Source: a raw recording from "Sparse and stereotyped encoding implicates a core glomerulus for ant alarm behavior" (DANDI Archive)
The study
The authors image odour-evoked calcium responses in the antennal lobe of living clonal raider ants (Ooceraea biroi), asking how alarm pheromones are represented across glomeruli and how alike this is between individuals. Odours are alarm pheromones, general odorants or paraffin oil (control).

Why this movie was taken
It is one trial of many, from the unilateral alarm pheromone set, and was not chosen for what it shows. The ant is a worker 91-98 days into adulthood (ie1-DsRed, ObirOrco-QF2, 15xQUAS-GCaMP6s). GCaMP6s in olfactory sensory neuron axons brightens as calcium rises. 12% 4-methyl-3-hexanol is given from 2.3 to 7.3 s. Right antennal lobe; up is lateral, right is anterior, though the picture may be rotated or mirrored. Two-photon, 0.83 volumes/s, 40 frames, 0 to 47.18 s, 0.385 µm per pixel. Each frame is a maximum projection of 8 of 33 planes (35-140 µm deep), so depth is lost; sideways movement is corrected. Left: fluorescence, dim planes brightened. Right: largest dF/F among planes against the first two volumes, black 0% or less to white +423%; falls are not shown, and movement or depth drift can cause speckle, patches or bright edges.

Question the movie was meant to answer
Does fluorescence in the antennal lobe change around the odour pulse and, if so, where, when and for how long?

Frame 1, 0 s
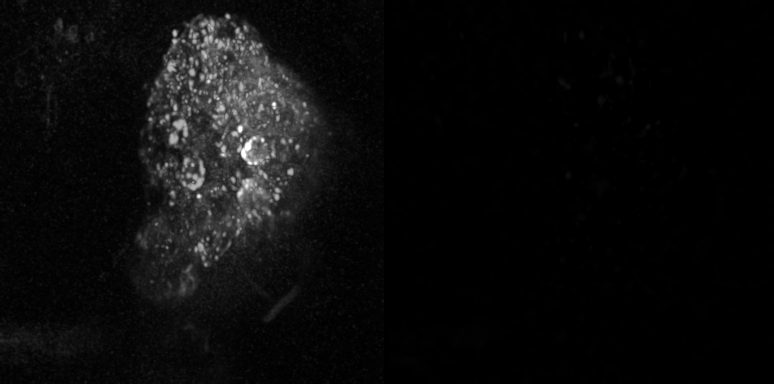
The right antennal lobe of a living worker is at rest here, about two seconds before the alarm pheromone arrives. Olfactory sensory neurons in the antenna send axons into this lobe, where those expressing the same receptor generally converge on one glomerulus and synapse onto projection neurons and local interneurons. Clonal raider ants have roughly 500 glomeruli, reflecting a greatly expanded odorant receptor family. Orco is the co-receptor these odorant receptors need, so the Orco driver puts GCaMP6s into most olfactory axons, and the signal reports presynaptic input rather than the lobe's output.

Resting GCaMP6s already outlines the lobe, with dense bright puncta, a few ring- or crescent-shaped profiles, and a dimmer, smoother lobule at one end. The puncta are probably axon swellings and terminals, and the rings may be axons wrapping the rims of glomeruli; uneven brightness may reflect expression or axon density as much as resting calcium. The dF/F map is almost empty, which is expected because this volume is part of its own baseline, so it cannot rule out steady spontaneous firing.

The pulse of 4-methyl-3-hexanol will test whether its receptors drive calcium into a few glomeruli or many, and how long that input lasts.

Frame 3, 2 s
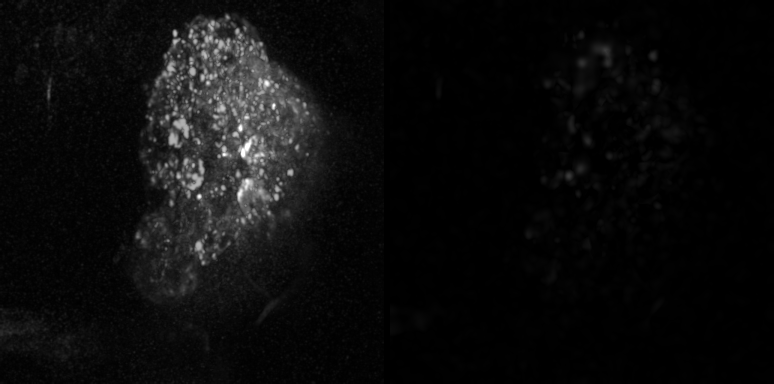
The olfactory axons have not yet shown a clear response to the alarm pheromone. This volume falls at about 2.4 s, right at the nominal pulse onset, so odour may have barely reached the antenna, and receptor transduction and the rise of GCaMP6s add further delay.

The lobe itself has probably shifted in depth. The bright ring becomes a thick crescent with puncta beside it, its neighbour's rim breaks up, and rounded outlines become clearer in the dim lobule. Coordinated calcium changes would not readily redraw so many shapes at once, whereas a living brain is moved by muscle, gut and haemolymph pumping. These changing profiles fit the earlier guess that axons form curved shells around glomeruli.

The dF/F map gains weak specks scattered across the lobe, plus a faint line outside it, a pattern better explained by this movement. A few slightly stronger patches toward the lateral end could be early input, but only persistence would show that.

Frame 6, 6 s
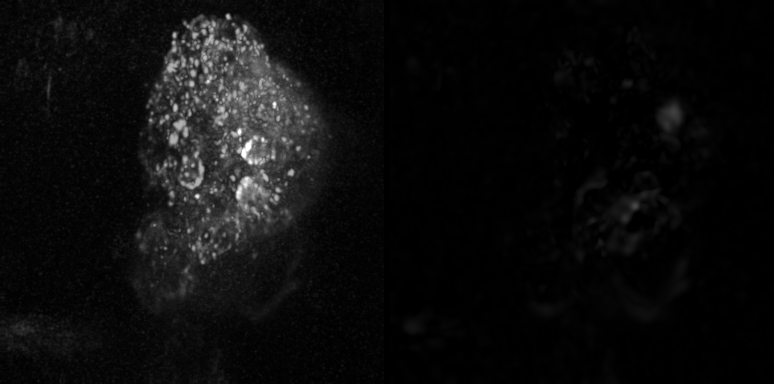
The alarm pheromone may now be driving calcium into the axons of one glomerulus, or a tight cluster. A compact, smooth dF/F patch appears on the lobe's anterior-lateral side, where nothing comparable stood out in earlier volumes. At about 6 s it is roughly 3.6 s after nominal onset but still within the pulse; odour travel to the antenna, transduction and GCaMP6s rise could all contribute to the delay. One volume cannot separate this from tissue moving into view, so its persistence matters.

The lobe has also shifted in depth again: the broken rims close back into rings, and a faint curved sheet shows outside the medial end. The thin dF/F arcs following these edges are therefore probably movement, and the brighter patch among them stays ambiguous.

The weak lateral patches noted at 2 s lasted to about 5 s, then faded as the lobe shifted, so persistence alone was too weak a test; they were probably displacement.

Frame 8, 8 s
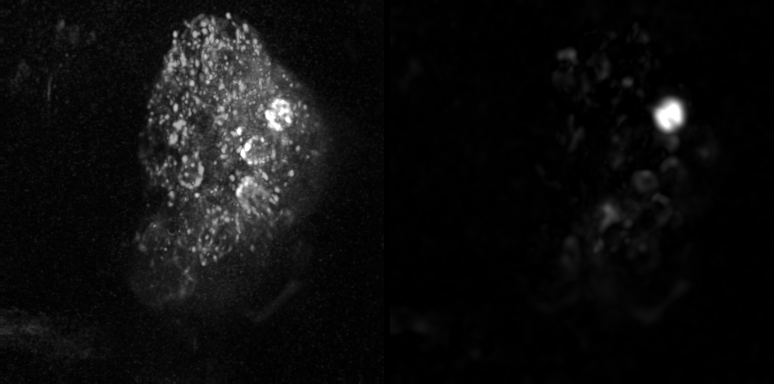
The alarm pheromone is now strongly driving the olfactory axons of what looks like one glomerulus on the lobe's anterior-lateral side. The faint patch from 6 s stays in place and brightens over each of the next two volumes, reaching the top of the dF/F scale (about +423%). In raw fluorescence, axons that were barely distinguishable at rest now form a compact rosette of bright puncta, while the neighbouring rings keep nearly the same brightness and shape. That settles the doubt at 6 s: calcium is rising here, because a depth shift should have altered those neighbours too.

The puncta are probably presynaptic swellings where spikes open calcium channels, feeding transmitter release. Calcium signal is still climbing about 1 s after nominal odour offset, perhaps because odour lingers, receptors keep signalling, or slow GCaMP6s lags.

A smaller central patch, well medial to the active glomerulus, jumps up in this same volume and is the strongest of the secondary changes. It and the weaker rings and patches elsewhere, including a glomerulus-sized ring medial to the active one, could be minor input or residual movement.

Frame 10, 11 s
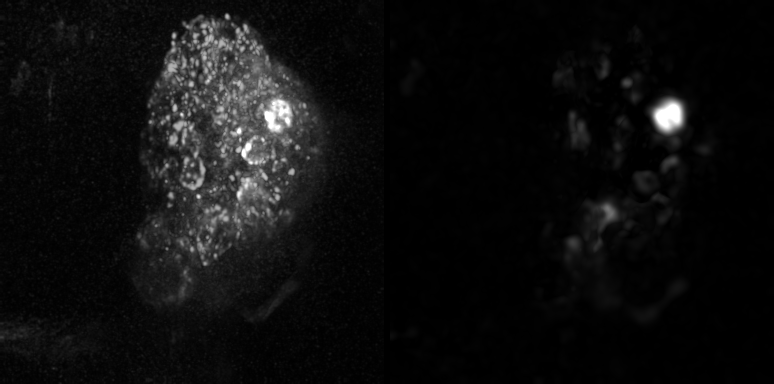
The olfactory axons of the responding glomerulus are still holding high calcium at about 10.9 s, some 3.6 s after nominal odour offset. Their bright rosette stays in place and looks slightly fuller, and the dF/F core does not shrink. Because dF/F is clipped at the top of its scale, the exact peak, or a small early decline, cannot be read.

GCaMP6s lag alone probably does not explain such a long hold. Pheromone lingering in the air stream or antennal sensilla, or prolonged receptor firing, could keep calcium entering the terminals; slow calcium clearance could add to it.

No other region responds as strongly, which fits input largely restricted to axons sharing a receptor. The central patch dips at 10 s and then brightens past its 8 s level, to about +190% at its brightest point, while its raw puncta brighten too. Its timing resembles the main response, so a smaller second input is plausible, although a nearby crescent loses its sharp rim, showing that the tissue is also moving in depth. The weak medial ring changes little.

A pair of elongated patches also emerges on the posterior side by about 10 s. The puncta there that were bright at rest do not brighten; the gain lies in the gaps between them, which suggests displaced axons more than rising calcium.

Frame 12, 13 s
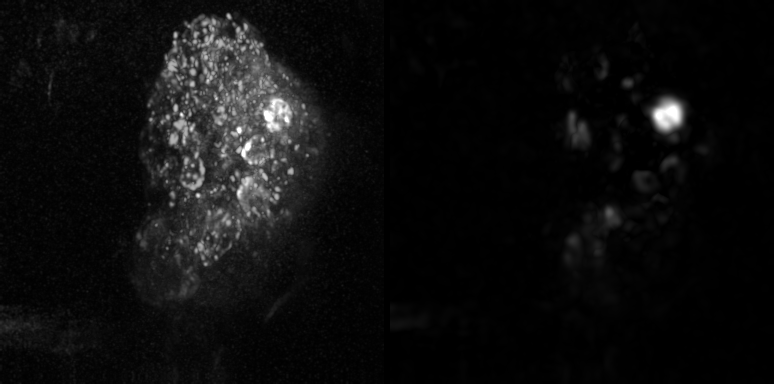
The olfactory axons of the responding glomerulus have probably begun to lose calcium, but only slightly, about 6 s after nominal odour offset (this volume is near 13.3 s). The clipped dF/F core is a little smaller at 12 s, then shrinks to less than half its area as brighter lobes separate from dimmer gaps, and the raw rosette opens into separate puncta. Recovery would require receptor firing to fall as pheromone clears, while pumps and exchangers remove calcium from the terminals and GCaMP6s releases it. The unevenness may reflect swellings clearing at different rates, or simply more axon in some places.

A depth shift could contribute: the neighbouring crescent sharpens again, and the sheet outside the medial end shrinks to a thin streak. The decline therefore needs to continue to be convincing.

The weak medial ring stays nearly constant through this shift, keeping minor input possible. The central patch also shrinks and dims, as a smaller odour-driven input would, but the tissue is moving at the same time, so it remains ambiguous. The posterior pair does the opposite and keeps growing, as gaps between its resting puncta continue to fill; it is not recovering with the odour response. Strong activity is still confined to the one glomerulus.

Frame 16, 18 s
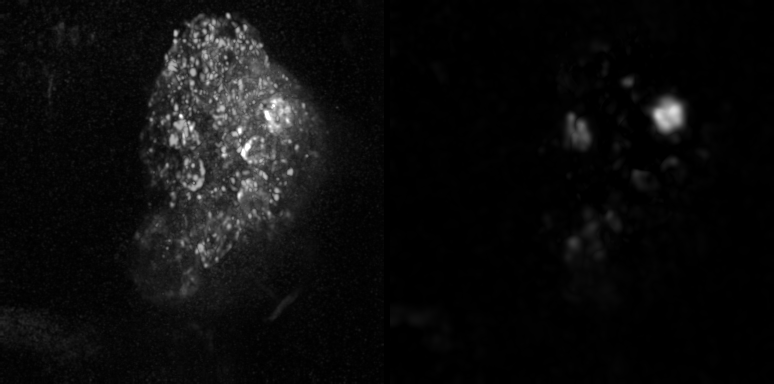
The responding glomerulus's olfactory axons are now losing calcium, but slowly: about 11 s after nominal odour offset (this volume is near 18.1 s) they remain far above rest. Their dF/F core dims unevenly while its footprint hardly shrinks, as expected if calcium falls within the same terminals. This supports the tentative decline at 13 s. GCaMP6s decay alone would probably be faster, so lingering pheromone or continued receptor firing likely still feeds calcium in, partly offsetting its removal.

Some of the dimming may still come from depth movement: the rosette's puncta blur, a rounded profile medial to it loses its edge, and the streak outside the lobe thickens.

The weak medial ring and central patch fade too, but as the lobe shifts, so minor input there remains unproven. The posterior pair instead keeps brightening, from about +64% to +90%. The puncta that were bright there at rest are no brighter, while the dim gaps between them have filled in, so displacement of axons into those gaps explains it better than spontaneous or odour-driven activity. Strong activity has not spread.

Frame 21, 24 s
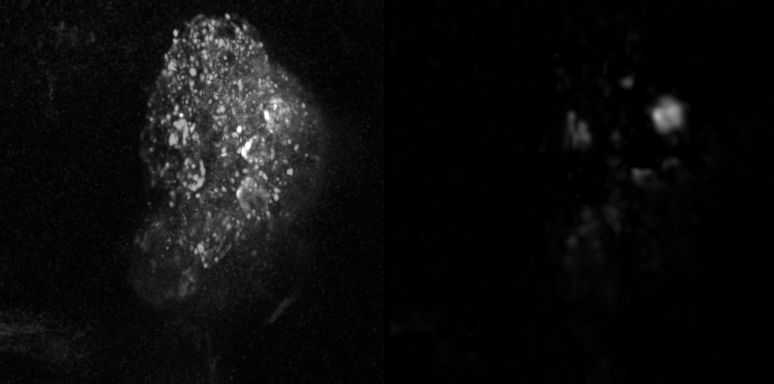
The responding glomerulus's olfactory axons keep losing calcium slowly, yet about 17 s after nominal odour offset (this volume is near 24.2 s) they remain well above rest. Their dF/F core falls to about half its plateau and keeps its footprint, while the raw rosette sinks toward its surroundings, leaving a few bright puncta. The lobe shifts back and forth in depth meanwhile, blurring and re-forming the neighbouring ring, but the decline continues through these shifts, so falling calcium explains it better than movement. Such gradual recovery fits receptor firing that wanes as residual pheromone clears, with slow calcium removal from the terminals as another possible cause.

The posterior pair wavers and ends dimmer than at 18 s, but it persists; waxing and waning with lobe position fits displacement. The medial ring returns but changes shape, and a central patch brightens near 21 s, then fades; neither is convincing input. Strong activity remains confined to one glomerulus.

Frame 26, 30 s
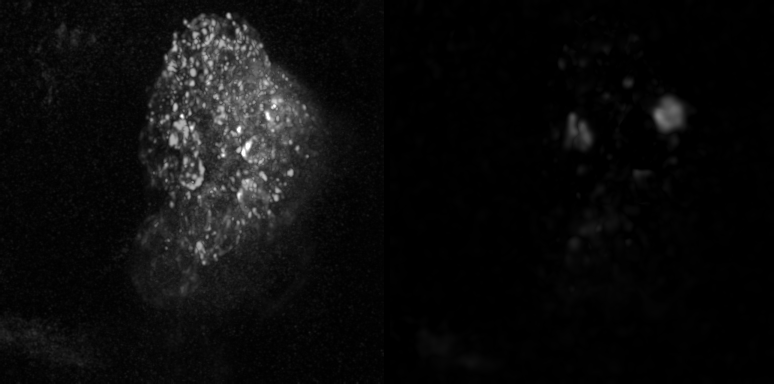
The responding glomerulus's olfactory axons continue their slow loss of calcium, but about 23 s after nominal odour offset (this volume is near 30.2 s) they have still not returned to rest. Their dF/F core dims while keeping its outline, and in raw fluorescence the rosette is now hard to pick out beyond a few bright puncta. Each step is small, so recovery is clearly much slower than onset, consistent with residual receptor drive or slow calcium removal.

The posterior pair does not share this decline: it brightens after 24 s and then slips back to near its 24 s level. Lasting signal with a different time course could be sustained activity, but movement carrying these axons into positions that were dim at baseline would look the same, and fits better because its resting puncta have not brightened. The streak outside the medial end disappears by 29 s, so the lobe is still moving. The medial ring has thinned to a faint edge, giving no further support for input there.

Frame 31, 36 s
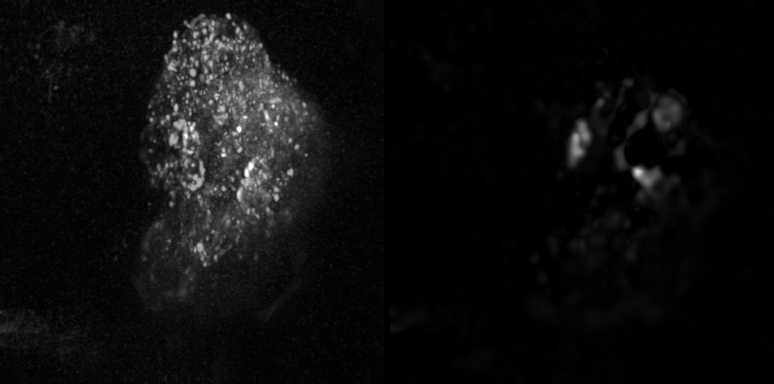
The ant's lobe probably moves abruptly at about 36.3 s, after several seconds in which the responding glomerulus simply kept losing calcium slowly. Through 35 s that glomerulus's dF/F dims in small steps with its outline intact. Even after the jolt, some 29 s after nominal odour offset, it remains above rest, so residual receptor drive or slow calcium clearance is still plausible.

The jolt creates curved dF/F bands around a dark, glomerulus-sized void and a bright patch on its medial side, while nearby bright axon profiles change shape in raw fluorescence. Displaced glomerular rims explain this better than new input, although a spontaneous burst in the medial patch cannot be excluded from one volume.

The posterior pair nearly doubles before the jolt, from about +70% at 30 s to +133% at 34 s, and overtakes the fading glomerulus. Again the gaps between its resting puncta brighten far more than the puncta themselves, and the jolt then redraws it, so its signal depends strongly on tissue position. The streak outside the lobe returns intermittently, so its loss at 29 s was weak evidence for steady drift.

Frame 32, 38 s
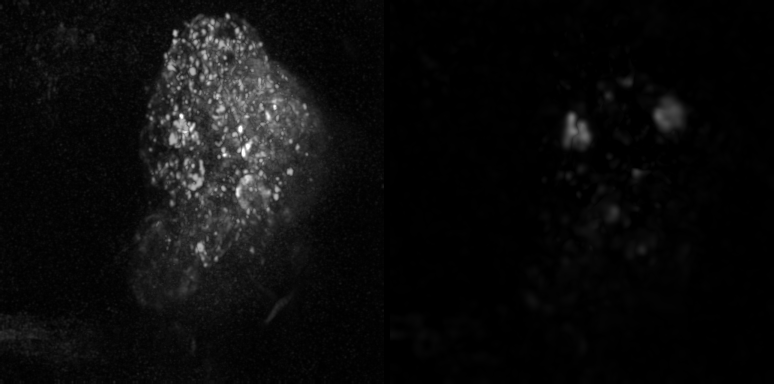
The ant's lobe has largely settled back after the jolt, within one volume (this one is near 37.5 s). The curved dF/F bands and dark void vanish, the broken axon profile beside them closes into a ring again, and the bright medial patch shrinks to a faint speck. A real calcium burst that strong should have left a GCaMP6s tail, and would not explain the returning shapes, so the patch was very probably displaced tissue.

The responding glomerulus's olfactory axons emerge at about the same modest dF/F and with the same rounded outline. About 30 s after nominal odour offset, they therefore still hold calcium above rest, and their slow decline does not depend on the jolt.

The posterior pair is again two separate elongated patches, still comparably bright. Its survival makes it more than a momentary motion artefact, but lasting displacement from the baseline position and sustained activity remain possible.

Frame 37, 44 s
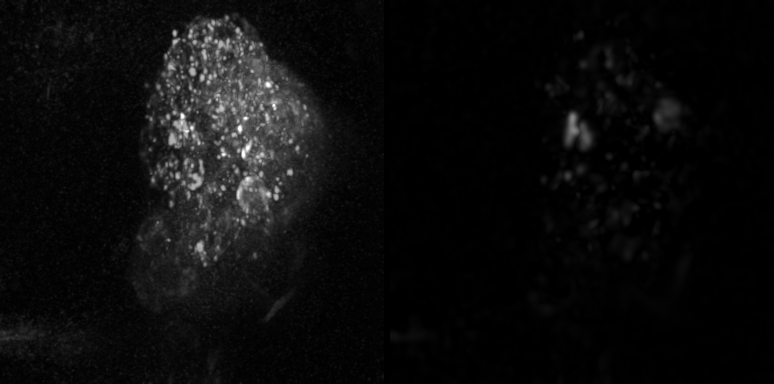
The responding glomerulus's olfactory axons keep losing calcium slowly but have not reached rest about 36 s after nominal odour offset (this volume is near 43.6 s). Their dF/F is dimmer than at 38 s, with the same rounded outline, and the raw rosette no longer stands out from neighbouring puncta. A tail this long far exceeds GCaMP6s decay, since calcium leaves the indicator at roughly 1-5 per second (PMC5138832), so residual pheromone, persistent receptor firing or slow calcium removal probably still contributes, although a lasting depth offset could now make up part of so small a remainder.

The posterior pair, already the brighter of the two at 38 s, now has nearly twice the glomerulus's dF/F, mainly because that glomerulus has fallen while the pair changes little. It therefore does not follow the odour response's recovery. Its resting puncta remain about as bright as at the start, so lasting displacement of axons is the better explanation, with sustained activity less likely.

Weak specks come and go across the lobe, and a faint central patch vanishes within a volume, as expected from small movements. No new glomerulus is recruited.

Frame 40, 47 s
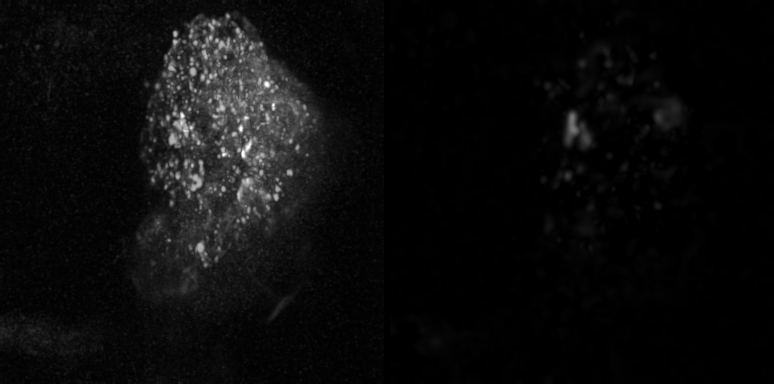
The responding glomerulus's olfactory axons end the recording with calcium apparently still above rest, about 40 s after nominal odour offset (this volume is near 47.2 s). Their dF/F patch is faint, about an eighth of its plateau, yet it dims in every volume since 44 s, so slow recovery is continuing rather than stalled. The lobe keeps rocking in depth: the large ring's far rim breaks up, closes and breaks again, and the sheet outside the medial end briefly widens at 45 s. Displacement could therefore supply part of this small remainder.

The posterior pair stays in place and fades only slightly. Its resting puncta never brightened appreciably while the gaps between them did, so displaced axons remain the likelier cause.

Overall, the alarm pheromone gave one strong, glomerulus-sized input, detectable from about 6 s, near its peak from 8 to 12 s, falling to half by about 24-25 s and still fading at the end. Such focal drive fits axons sharing one sensitive receptor. The central patch that rose and fell alongside it may be a second, weaker input, and deeper responses could be missed in these 8 planes.

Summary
Olfactory sensory neurons carry odour signals from the antenna into the antennal lobe, where axons sharing a receptor generally converge on one glomerulus. GCaMP6s here reports calcium in those axons, the lobe's input. At 0-5 s no convincing response appeared. At about 6 s, during the 4-methyl-3-hexanol pulse, a faint patch arose on the anterior-lateral side (directions are provisional). By 8 s it was a saturated, glomerulus-sized response: axons barely distinguishable at rest became a bright rosette while neighbouring rings changed little, so calcium rose rather than tissue merely moving. The response stayed near its peak to about 12 s, then faded slowly, reaching half its plateau at about 24-25 s and about an eighth of it at 47 s. A weaker central patch rose and fell over the same seconds and may be a second input. Lingering pheromone, continued receptor firing or slow calcium removal could sustain the tail. The lobe also moved in depth throughout, most abruptly at 36 s, producing transient bands and a bright medial patch that largely disappeared within one volume.

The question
Yes for the main response. Fluorescence rises strongly in one compact, glomerulus-sized region on the anterior-lateral side. It is faint at 6 s, strong by 8 s, near its peak to about 12 s, then declines and is still about +46% at 47 s. The 0, 8, 18 and 47 s frames show this sequence. A repeat pulse in the same worker gave the same place, onset and slow decline, whereas its paraffin oil trial showed no comparable glomerulus-sized rise, so the response is to the odour and not to the air pulse. Selectivity for this pheromone over other odours is untested here. Clipping hides the exact peak, and movement makes the end of recovery uncertain. The central patch, about +190% at its brightest point near 11 s, is a plausible minor response; the medial ring is weaker still. The 36 s frame shows how strongly movement can mimic activity, and only 8 of 33 planes are shown.

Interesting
1. The input outlasts the pulse by tens of seconds, decaying with a time constant near 17 s, far slower than GCaMP6s itself (PMC5138832). It could prolong alarm signalling, or merely reflect odour clearing slowly. I am confident of the long tail, not its cause. Measuring odour at the antenna with a photoionisation detector, recording sensilla, and varying pulse length and concentration would separate these.

2. A posterior pair of elongated patches emerges by about 10 s, persists, and exceeds the responding glomerulus from about 34 s. I favour displacement: its resting puncta do not brighten appreciably while the gaps between them do, and in the repeat trial similar patches appeared only at about 19-23 s. Sustained activity is less likely but not excluded. Full-stack registration and a calcium-insensitive label in the same axons would test this.

3. The central patch may be a second, weaker glomerulus. Clonal raider ants have several glomeruli that respond to alarm pheromones (PMC11265976), and two other workers given this pulse showed a clear second focus medial to the main one, though I cannot say it is the same glomerulus. Confidence is low because movement affects this region, also in the paraffin oil trial. All 33 planes, with repeats aligned in depth, would tell.

